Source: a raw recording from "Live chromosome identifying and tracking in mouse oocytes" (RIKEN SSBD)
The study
The authors film single live mouse oocytes in 3D during meiosis I and follow individual chromosomes, to ask how chromosome size and position on the spindle relate to segregation errors.

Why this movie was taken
It is one of nine control-IgG oocytes (B6D2F1/J) from an experiment in which Trim-Away, antibody-directed degradation, targets the cohesin subunit Rec8; Rec8-depleted oocytes are not included. Mouse age, IgG dose and treatment time are unknown. Left: maximum projection of 17 confocal planes 1.5 µm apart; magenta, H2B-SNAP (chromosomes); green, tdTomato-CENP-C (kinetochores); overlap whitish. Channel identities are inferred from appearance. Right: transmitted light, middle plane, same field. Each panel is 30.4 µm wide (0.059 µm per pixel), only part of the oocyte. 200 frames, 3 min apart according to the archive, 0 to 597 min from the start of recording; no printed clock. The stack was apparently top-hat filtered and registered, so black edges shift, and the field probably follows the chromosomes, hiding their travel through the cell. The spindle is unlabelled and may lie at any angle; the projection hides depth. Contrast is fixed, with no bleach correction.

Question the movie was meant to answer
In an oocyte given control IgG, how do the chromosomes and their kinetochores change in arrangement and position over about 10 h, and when?

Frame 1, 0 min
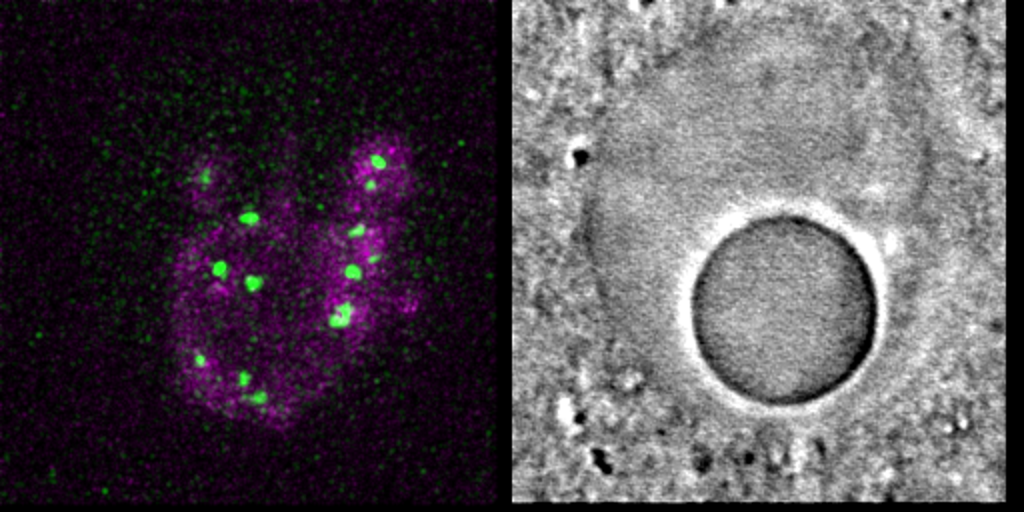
This is a fully grown mouse oocyte at prophase I, with its nucleus, the germinal vesicle, still intact. Its 20 bivalents are pairs of homologous chromosomes held together by crossovers and by Rec8 cohesin along the arms. When Cdk1 activates, the nuclear envelope normally breaks down, the chromosomes condense, and a spindle without centrosomes assembles around them. The bivalents then align over several hours, until separase cleaves arm Rec8 and homologues part, one set going into a polar body. Trim-Away would destroy Rec8 early; control IgG has no such target, so this oocyte should show how intact bivalents behave.

At the start, transmitted light shows a smooth nucleoplasm about 20 µm across, bounded by a faint envelope that excludes granular cytoplasm, and one round nucleolus about 11 µm wide. H2B is dim and diffuse, so the chromatin is not yet condensed into separate bivalents. It lies mainly around the nucleolus, with an arm reaching into the nucleoplasm, resembling the surrounded-nucleolus state of meiotically competent oocytes. CENP-C forms about a dozen spots of unequal size, far fewer than 40 kinetochores, so many centromeres are probably clustered, although projection overlap also lowers the count. The spots over the nucleolus probably sit on its upper or lower surface.

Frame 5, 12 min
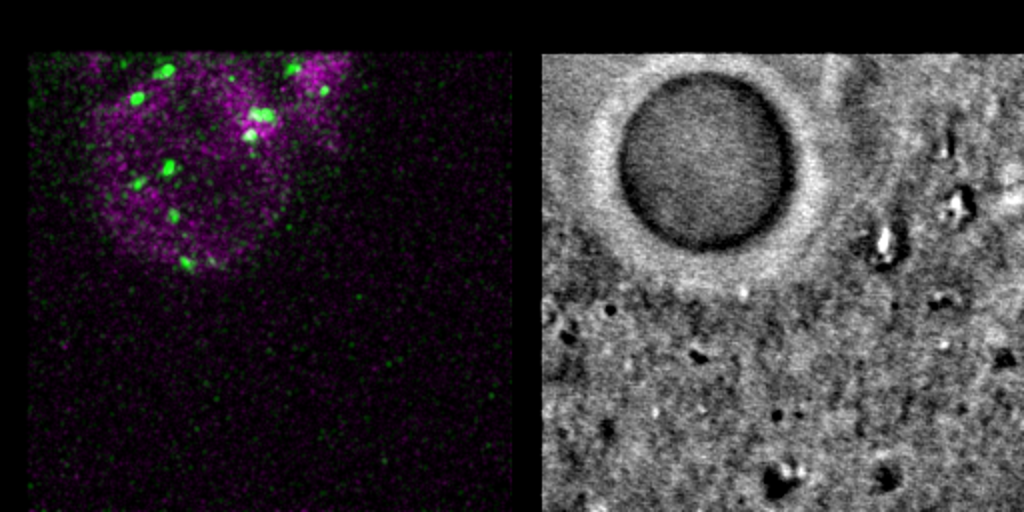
The oocyte is probably still in prophase arrest or just leaving it: no breakdown of the germinal vesicle and no condensation into bivalents is evident. Through 9 min, the faint haze of unbound CENP-C stays inside the nucleoplasm, whereas a ruptured envelope would let it spread. At 12 min granular cytoplasm still stops short of the round nucleolus, although registration has cropped the rest of the nucleus, so its envelope cannot be checked and the lower spot count is not a loss of kinetochores. H2B remains a diffuse shell around the nucleolus.

The centromere clusters do move, however. One CENP-C spot over the nucleolus separates from its neighbour from about 2 to 4 µm, mostly between 3 and 6 min, and the large spot beside the nucleolus resolves into two. The chromatin probably shifts across the nucleolar surface, perhaps pushed by cytoplasmic forces or early loosening from the nucleolus. Rotation in projection could also produce this, so it does not show declustering.

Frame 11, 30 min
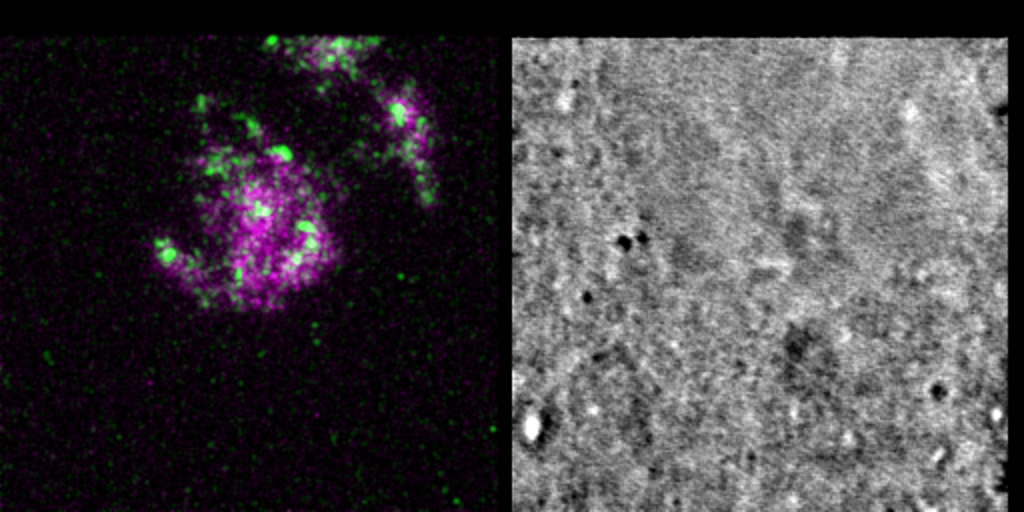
The oocyte has left prophase arrest and is probably going through germinal vesicle breakdown. At 21 min the nucleolus is still edged by a rim of clear nucleoplasm. At 24 min granular cytoplasm reaches the edge of the little chromatin in view and the rim is missing, and by 27 min a deeper stretch of chromatin lies in granular cytoplasm with no nucleolar outline. The nucleus lay largely outside the field from 15 to 27 min, so the 24 min view covers only its edge, and breakdown is best bracketed between about 21 and 27 min. A smoother zone among the chromatin at 30 min may be nucleoplasm that organelles have not yet invaded.

The chromatin has begun condensing: H2B is already brighter at 27 min, and the thin shell, 11 to 12 µm across, has become a mass about 8 µm wide by 30 min, with separate strands and patches around it. Cdk1 activity probably drives both changes, dismantling lamina and nucleolus while condensin compacts the chromosomes. CENP-C now shows many more, smaller spots over this chromatin, so centromere clusters are probably opening, although unbound or newly recruited CENP-C could add grains. Individual bivalents cannot yet be resolved.

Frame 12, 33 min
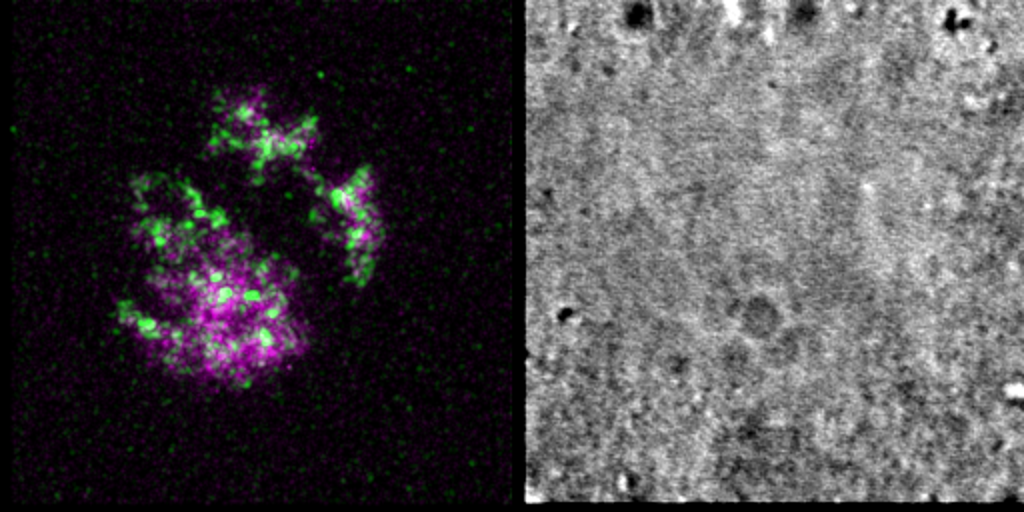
The chromatin is condensing and apparently drawing inward while still spread through what was the nucleus. With the whole set now in view, H2B forms one dense mass, probably where the nucleolus was, plus separate patches around an H2B-poor space, spanning about 19 by 15 µm. A bright CENP-C cluster in the side patch and another on the far edge of the main mass close from about 16 to 14 µm. Shrinkage of the former nuclear space, perhaps with cytoskeletal forces, could do this, but so could rotation in projection.

Transmitted light supports residual nucleoplasm: a smooth zone coincides with the chromatin, with no clear envelope edge, so organelles have not yet invaded. A round body about 2.5 µm wide over the main mass may be a nucleolar remnant.

CENP-C grains are brighter and line the peripheral strands, so probably not all mark kinetochores; some may be CENP-C bound along the chromatin. Bivalents remain unresolved, and nothing yet indicates spindle organisation.

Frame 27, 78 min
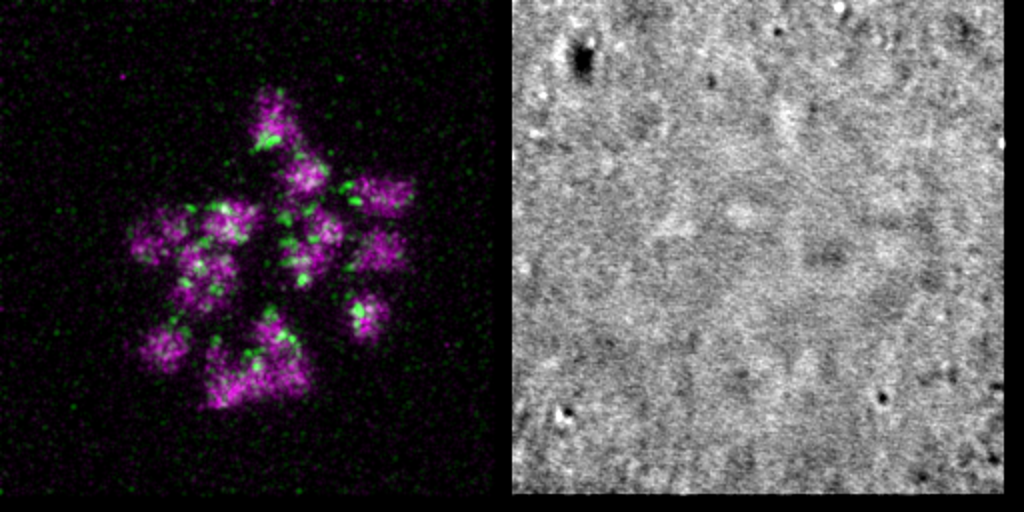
The chromosomes individualise and then spread apart, probably as condensin shortens and stiffens them and microtubules begin to push them outward. The set first draws in slightly, from about 18.5 to 17 µm in its longer direction by 48 min. The dense mass then loosens into lobes at 54 min, which pull apart into mostly separate bodies between about 63 and 78 min. By 78 min these bodies lie around a chromatin-poor centre and span 19 to 20 µm. Rotation could alter the span, but not easily open so many gaps. About a dozen bodies are countable, so some of the 20 bivalents still overlap.

CENP-C along the chromatin falls to little more than half its peak, leaving discrete spots at chromosome edges; this supports much of the 33-min signal having been non-kinetochore. From 51 min the brightest spots hold their intensity while the chromatin signal keeps falling, so bleaching is not the main cause. Many outer chromosomes now point their kinetochores inward and their arms outward. In other mouse oocytes, microtubules first form a spherical spindle and chromosomes move along its surface (PMC12457643). The same is likely here, but the spindle is unlabelled and no axis or plate is evident.

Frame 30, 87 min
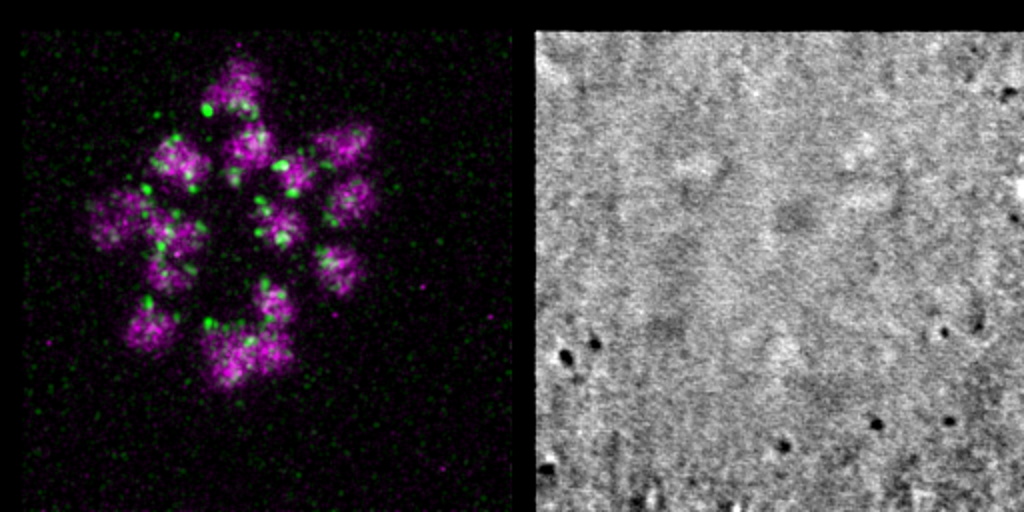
The chromosomes have nearly stopped spreading and are now resolving into individual bivalents, still arranged around a chromatin-poor centre. The set remains about 19 to 20 µm long and 17 µm wide. The two overlapping bodies on the kinetochore-rich side of the centre come apart by 81 min, and a larger mass opposite them becomes two by 84 min. About 15 bodies are now countable, and most look rounder and better bounded. Ongoing condensation and microtubule pushing probably drive this, although rotation could uncover some gaps.

CENP-C is now mostly discrete spots, many still facing the centre. In the outermost chromosome, an elongated cluster at 78 min resolves by 81 min into two spots, which stay about 2 to 2.5 µm apart through 87 min. These are probably the kinetochores of its two homologues, drawn apart or merely turned into view. Two spots alone cannot show attachment to opposite poles, and the ring-like arrangement still has no evident spindle axis or metaphase plate.

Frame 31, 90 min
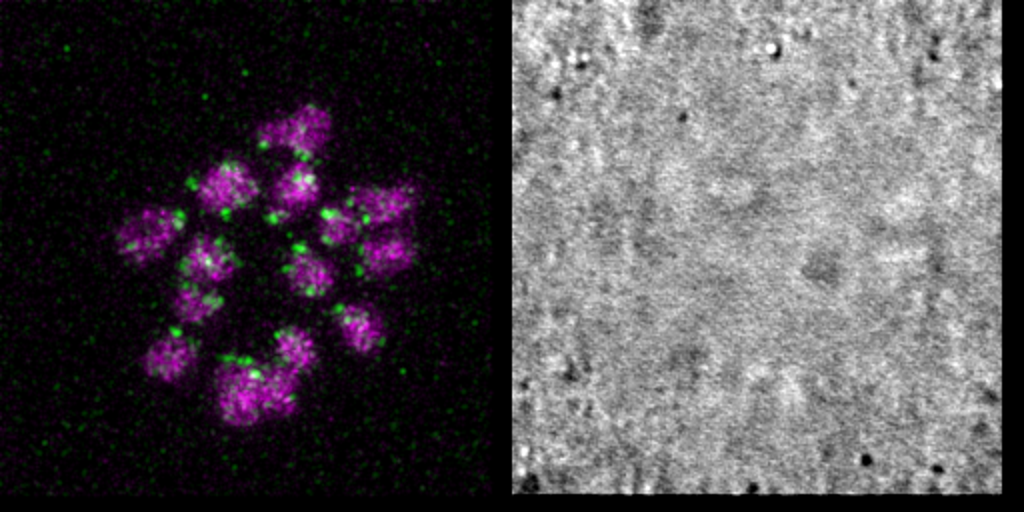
The bivalents hold their ring-like arrangement while the whole set rocks. In 3 min it rotates by roughly 10° in the image plane, undoing a similar turn in the opposite sense since 84 min, and its span stays near 20 by 17 to 18 µm. Faint features in the surrounding transmitted light shift similarly, so the oocyte or its central cytoplasm probably rotated back and forth, or registration contributed; this is not evidence of spindle assembly.

Small local changes remain. The two abutting bivalents on the side away from the kinetochore-rich bodies now show a clear gap, while the pair at the far end still overlaps. The outermost chromosome keeps its two CENP-C spots about 2.4 µm apart, so that spacing persists through the turn. In one upper peripheral bivalent, CENP-C now stands at its outer edge as well as on its inner face; this may be a homologue's kinetochore turning into view, but one frame cannot show attachment or stretching. Many kinetochores still face the centre, with no metaphase plate.

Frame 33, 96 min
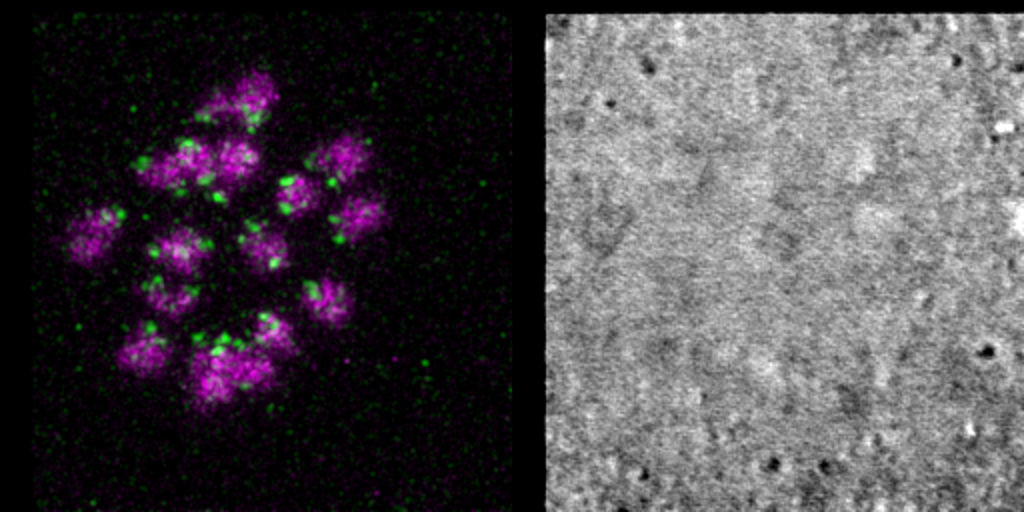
The oocyte is still in early prometaphase I, with its bivalents jostling around a shared centre and no sign of alignment. The widest crosswise spacing between opposite bivalents grows from about 14 to 15.5 µm, mostly by 93 min; the set then turns back by roughly 10° in the image plane, so it is rocking rather than rotating steadily. Microtubules pushing outward could account for the spreading, but tilt could also expose more of the ring.

The upper peripheral bivalent noted at 90 min now appears as two adjoining lobes, each carrying CENP-C. These may be two bivalents that had overlapped, so its outer and inner spots need not be one chromosome's homologous kinetochores; a single bivalent being stretched is the alternative. A small bivalent shifts toward a neighbour at 93 min and is clear of it again at 96 min, too brief an excursion to count as directed movement.

Many peripheral kinetochores still face inward. A bivalent near the centre keeps CENP-C at opposite edges, but without spindle labelling this does not establish biorientation.

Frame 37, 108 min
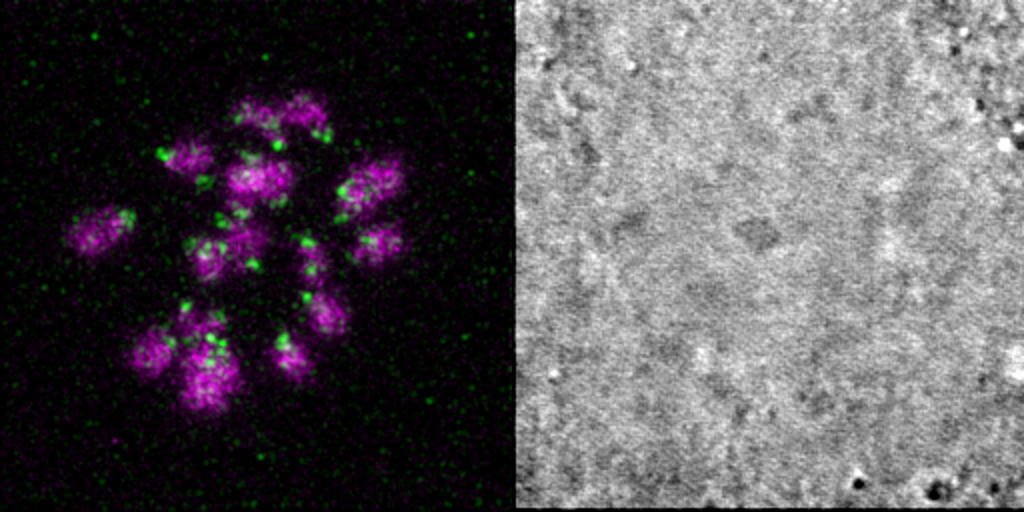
The oocyte is still in prometaphase I. Its bivalents are changing neighbours individually, but the set stays about 20 µm across and forms no metaphase plate. In the upper periphery, the two adjoining lobes separate by 102 min, the inner one overlapping the next bivalent; this favours two bivalents over a single stretched one. The freed bivalent carries CENP-C on its outer and inner sides, possibly its homologous kinetochores.

On the opposite side of the ring, a small inner bivalent meets a peripheral neighbour at 99 min, and the two stay overlapped through 108 min. The central chromatin broadens, then by 105 min opens into a body beside its neighbour and a slender one with CENP-C near both ends, about 2 µm apart. The slender body could be a bivalent under opposing microtubule pulls, or one merely turned edge-on.

Motors and growing microtubules probably drive these local moves, since neighbours go different ways, though tilt may contribute to the overlaps. Many peripheral kinetochores still face inward.

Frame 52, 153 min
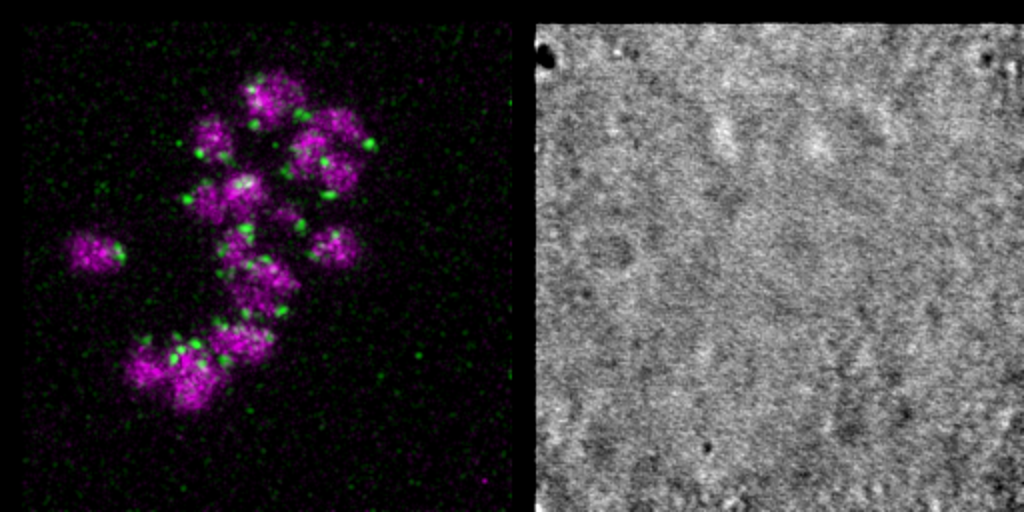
The bivalents are collapsing from an open ring into a curved band, the first sign of collective organisation. Leaving out the isolated bivalent on one side, the set narrows from about 15 to 11 µm, mostly between 123 and 138 min, while its length stays near 20 µm. Two bivalents from the side opposite the isolated one move inward and join the central and lower groups, closing much of the lower chromatin-poor space. In other mouse oocytes, chromosomes gather into an equatorial belt as the microtubule ball becomes bipolar. That may be starting here, roughly 2 h after envelope breakdown. Tilt could narrow the ring too, but would not readily explain these neighbour changes.

This is not yet a metaphase plate. The isolated bivalent stays outside with CENP-C at its inward tip, and the lower group's kinetochores still cluster on its inner face. The slender body meets a peripheral bivalent by 123 min; at 138 min CENP-C leads a thin chromatin extension from that pair toward the centre, suggesting microtubule pulling, but overlap blurs its identity.

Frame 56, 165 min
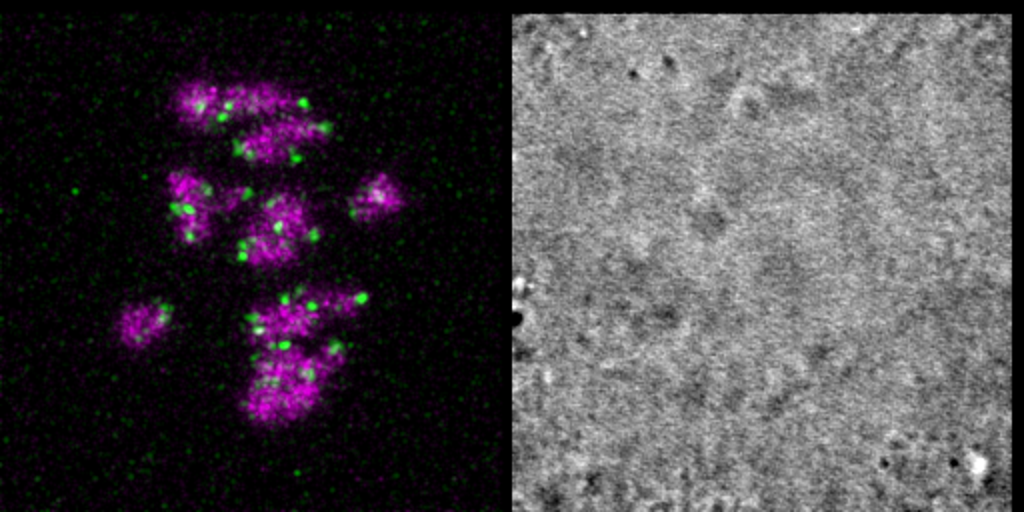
The bivalents hold their band without tightening it, and some now look stretched across it, as expected if microtubules are starting to pull on both sides. Leaving out the bivalents on either side, the band stays about 10 µm wide. In the upper and lower groups, rounded bodies become elongated and roughly parallel by 159 to 165 min, with CENP-C at or near their ends. In the lower group, CENP-C leads a thin chromatin extension that lengthens from 156 min. Overlapping neighbours could mimic stretching, so biorientation remains likely only for some.

The set also turns by about 30 to 35° in the image plane, almost all by 162 min, and its curve straightens while its length stays near 20 µm. Rotation of the oocyte or spindle cannot explain the internal rearrangement, though tilt might contribute. A gap opens between the central and lower groups.

Two bivalents remain outside on opposite sides, about 14 and then 16 µm apart, as one of them moves farther out. On the other, CENP-C still faces inward. This is still prometaphase, with a possible spindle axis across the band but no complete plate.

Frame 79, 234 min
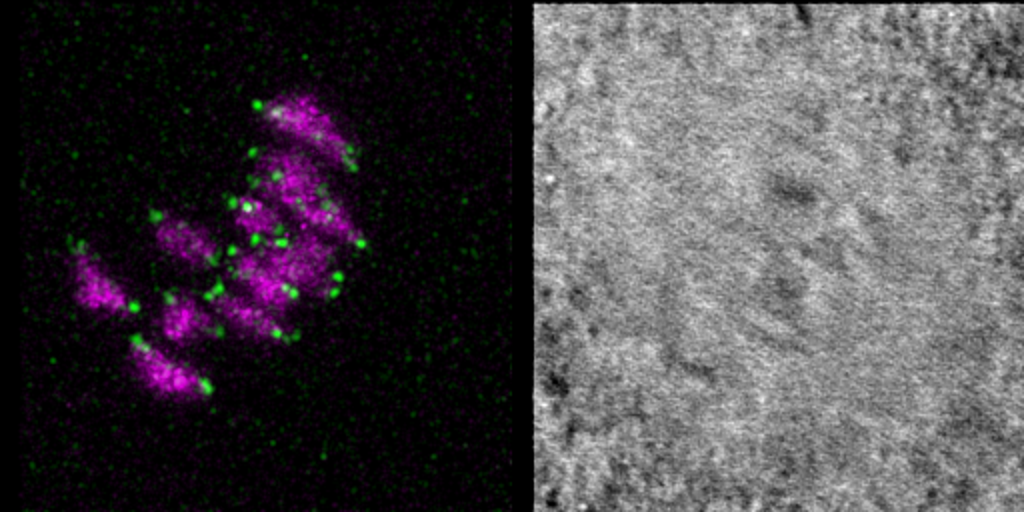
Most bivalents are now probably bioriented and beginning to congress on a bipolar spindle. The earlier band does not hold: by 177 to 189 min it opens and chromosomes spread across about 19 µm, so the gathering at 153 to 165 min was partly transient or a matter of viewing angle. Individual bivalents then stretch and turn parallel. One slender bivalent already has CENP-C at both ends, about 5 µm apart, by 189 min, and many share one orientation by 210 min. This fits homologous kinetochores being pulled toward opposite poles, with crossovers and arm cohesion resisting, though a few end-on or overlapped bivalents remain ambiguous.

Congression comes later. Between 222 and 234 min, the spread of bivalent centres along the common axis falls from about 15 to 9 µm as those on the lagging side move toward the main group. Tilt could contribute. Several bivalents still lie off the curved band, so this is late prometaphase, without a complete plate or any homologue separation.

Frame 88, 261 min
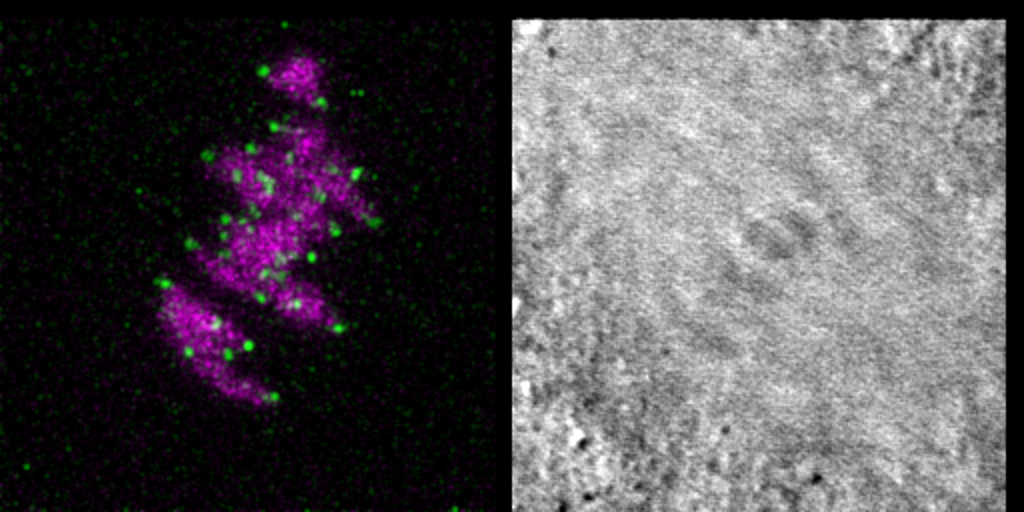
The spindle is now probably holding most bivalents in a loose equatorial band, but it has not tightened them into a plate. The isolated lagging bivalent reaches the lower group by 240 to 243 min, closing the largest gap. After that, the spread of bivalent centres along their shared long axis stays near 9 to 11 µm.

Position within the band keeps changing. One bivalent lies beyond the lower-right face at 258 min and is back against the main mass at 261 min, while the uppermost stands apart from 243 min on. Unequal microtubule pulls on homologous kinetochores could cause such shifts, though tilt can also expose or hide gaps.

Many bivalents remain parallel with CENP-C at opposite ends, as expected if crossovers and arm cohesion resist tension. In transmitted light, a zone free of granules extends along the same axis, which supports a spindle excluding organelles. No homologues have separated, roughly 4 h after envelope breakdown.

